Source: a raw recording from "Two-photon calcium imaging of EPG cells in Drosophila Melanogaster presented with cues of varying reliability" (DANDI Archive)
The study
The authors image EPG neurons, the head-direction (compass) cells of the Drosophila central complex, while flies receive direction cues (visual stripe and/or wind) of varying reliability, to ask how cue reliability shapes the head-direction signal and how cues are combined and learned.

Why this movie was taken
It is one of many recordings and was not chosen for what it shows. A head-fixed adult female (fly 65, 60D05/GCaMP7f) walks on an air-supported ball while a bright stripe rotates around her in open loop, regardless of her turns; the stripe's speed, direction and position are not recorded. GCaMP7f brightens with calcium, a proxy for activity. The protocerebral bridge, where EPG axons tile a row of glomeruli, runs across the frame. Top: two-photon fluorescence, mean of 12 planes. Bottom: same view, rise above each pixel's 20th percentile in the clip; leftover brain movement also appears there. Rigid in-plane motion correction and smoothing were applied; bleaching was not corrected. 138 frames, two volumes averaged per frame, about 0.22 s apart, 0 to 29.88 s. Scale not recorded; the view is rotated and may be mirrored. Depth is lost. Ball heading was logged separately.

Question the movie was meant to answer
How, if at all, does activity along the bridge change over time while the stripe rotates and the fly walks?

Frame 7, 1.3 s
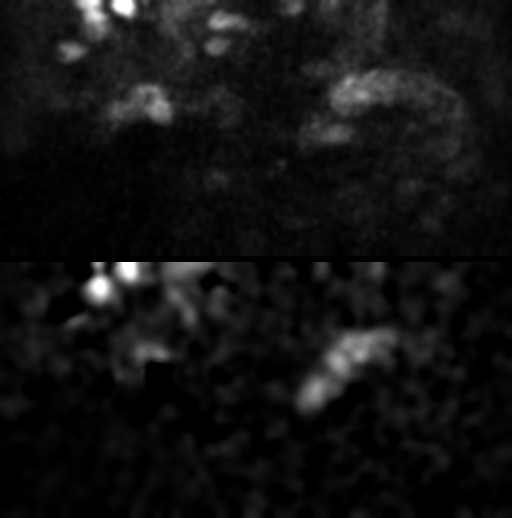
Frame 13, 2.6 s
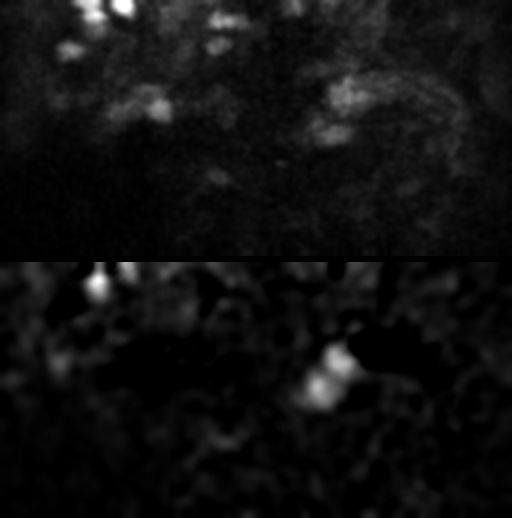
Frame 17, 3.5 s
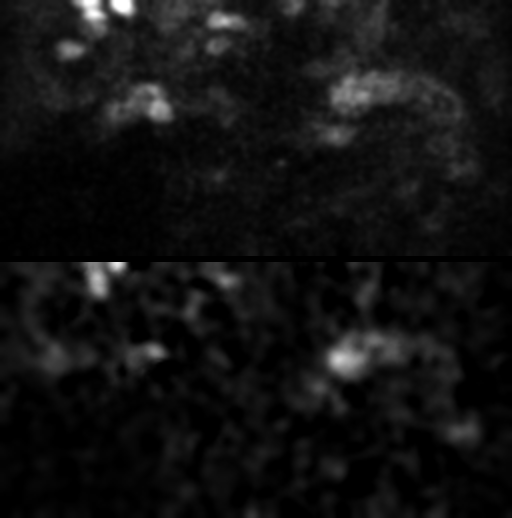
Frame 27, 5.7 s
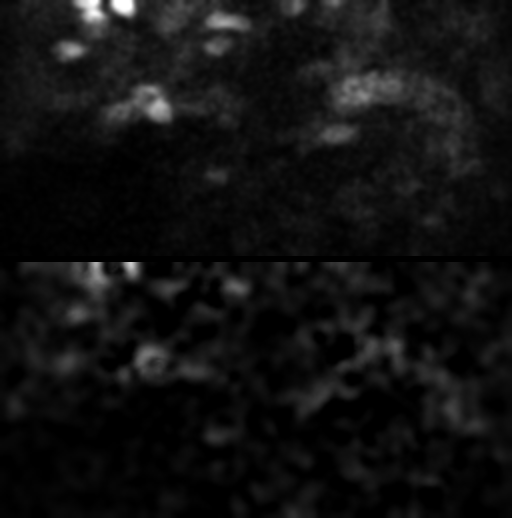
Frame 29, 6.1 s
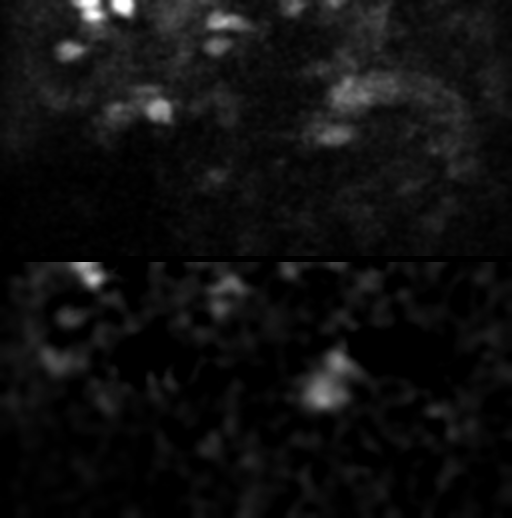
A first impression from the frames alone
EPG activity alternates between inner and outer glomeruli about every 1.9 s. Seen: inner glomeruli are active near 0.9, 2.6, 4.6, 6.5, 8.3, 19.8, 21.8, 24 and 28 s. The outer arch and the other half take roughly the opposite phase. Earlier analysis for the notes put the beat near 0.52 Hz and found it absent from the cell bodies. It also found half that rate in two other flies. Known: visual input through ring neurons can pull the bump. Inference: the circling stripe entrains the compass only partly. The 1.9 versus 3.9 s relation could mean different stripe speeds, a compass visited twice per circuit in some flies, or locking to every second cycle. The latter two would be more surprising.

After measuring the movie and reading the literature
Fly compass wobbles weakly while a stripe circles
In one clip of a walking fly watching a circling stripe, activity in her compass cells swung weakly back and forth about every 1.9 seconds, plausibly once per lap of the stripe, but the stripe's position was not available to prove it.

EPG neurons carry the fly's sense of direction as a bump of activity along the protocerebral bridge. The first reader saw it swing between inner glomeruli and the rest about every 1.9 s, and asked if a half-rate beat in other flies meant something odd.

First, what is missing or against. The stripe's position is not available, so locking to the stripe, the test the claim needs, was not run; nor was darkness. With no frequency chosen in advance, this clip does not pass (p = 0.13; peak regularity p = 0.24). A window near 180 deg/s gives p = 0.026-0.037, but was chosen after seeing the peak, and the closed-loop fly gives p = 0.041 in the narrow version.

What is seen: a 0.517 Hz line and 14 peaks at a median 1.96 s, inner and outer glomeruli in antiphase (r = -0.83). It is a ripple of 5-10% of baseline on a larger slow drift, and between 11 and 19.5 s the inner glomeruli hardly take part. Three of five open-loop movies, from two flies, have a line at 0.517-0.531 Hz, of which one passes the blind test; the other two flies have a strong circuit at 0.257 Hz.

Could processing have made it? Averaging two volumes per frame (4.6 frames/s) cannot alias a 30-200 deg/s stripe. I measured the raw-fluorescence panel, so the percentile subtraction did not create it. In-plane off-bridge motion explains 2% of the line here, though off-bridge shifts share the beat in the other two fast movies. Averaging 12 planes hides motion in depth, untested. A 30-s excerpt gives about 15 cycles and a resolution of 0.03 Hz.

Inferred: the source lists seven stripe speeds. The slow flies lie nearest to 90 and the fast movies nearest to 180 deg/s, so the 2:1 relation is most simply two stripe settings. But the list is dense: a random rate would lie as close with chance 0.43-0.65 raw, 0.07-0.42 after a clock correction, and fly 62's interval contains neither corrected speed. I hold this at about 65%.

The more surprising reading, two visits per lap, has little support: half-beat power is not above surrogates in 0 of 3 fast movies tested (p = 0.125, 0.32, 0.64), that is, none shows it. Rhythmic turning stays open, because heading is given once a second.

Nearest opened paper: PMC9729112, EPG neurons under an open-loop bar at 18 deg/s. The source's Extended Data Fig. 7 (bottom), not viewable, probably plots this experiment. What is left as new is a weak beat at a faster rate; no limit or mechanism is shown.

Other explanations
1. Two visits per lap of a 90 deg/s stripe (about 5%). For: half-beat rms 0.046 vs floor 0.031 here, but not above surrogates (p = 0.125). Against: same fly's second movie p = 0.32, fly 62 p = 0.64 at the half rate; both clean flies are dominated by their fundamental (0.66 vs 0.23; 0.81 vs 0.22). Not excluded.
2. Locking to every second lap (about 2%). Needs a ~370 deg/s stripe here, outside the listed range; for the slow flies a 180 deg/s stripe is not excluded without the log, but 90 fits directly.
3. Rhythmic turning or another rhythm of the fly (about 10%). Heading is sampled at 1 Hz, so 0.517 Hz aliases to 0.483; rank 33% here, 8% in rec_15982078, 85% in fly 62. Weak test; the small 0.506 Hz power in the closed-loop movie keeps it open.
4. Chance structure in noisy drift (about 10%). Blind p = 0.13 here and 0.06 in the same fly; only fly 62 passes.
5. Brain motion or leaked stripe light (about 8%). In-plane off-bridge shifts explain 2% of the line; no background peak at the beat; leaked light would be in phase everywhere. In rec_15982078 off-bridge shifts share the beat (10.8x local) and removing them keeps 78%; in fly 62 the top-band shifts also do (11.2x). Motion in depth was not testable.

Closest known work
PMC9729112 (opened, passages): nearest. EPG neurons recorded, and imaged with jGCaMP7f, while a bright bar rotated continuously in open loop; cue influence measured by offset and mutual information. Same: EPG cells, circling bar, open loop. Different: ~18 deg/s, ellipsoid body, ExR2 dopamine manipulation. Left as new: only a weak antiphase beat at ~0.52 Hz in the bridge.
PMC12321575 (source, opened in passages): same protocol, seven speeds; its Extended Data Fig. 7 (bottom) could not be seen.
PMC5440168 (opened): no match for open loop or optic flow.
PMC4704792, PMC7753972, PMC6320684 (tried): not in the open collection, untested.
Eight searches returned no closer paper.

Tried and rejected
Whole-frame shift regression as motion control: removes the real bump as well, replaced by off-bridge shifts. Standing-vs-travelling index: uninformative, 0.21-0.26 in the full-circuit flies and 0.31 here. Heading alias test: weak. Nearness to listed speeds as strong evidence: withdrawn after computing chance. First motion script failed on a library argument. Stripe direction vs turning direction: not settled, orientation unknown. Speed dependence of tracking: not tested within a fly.

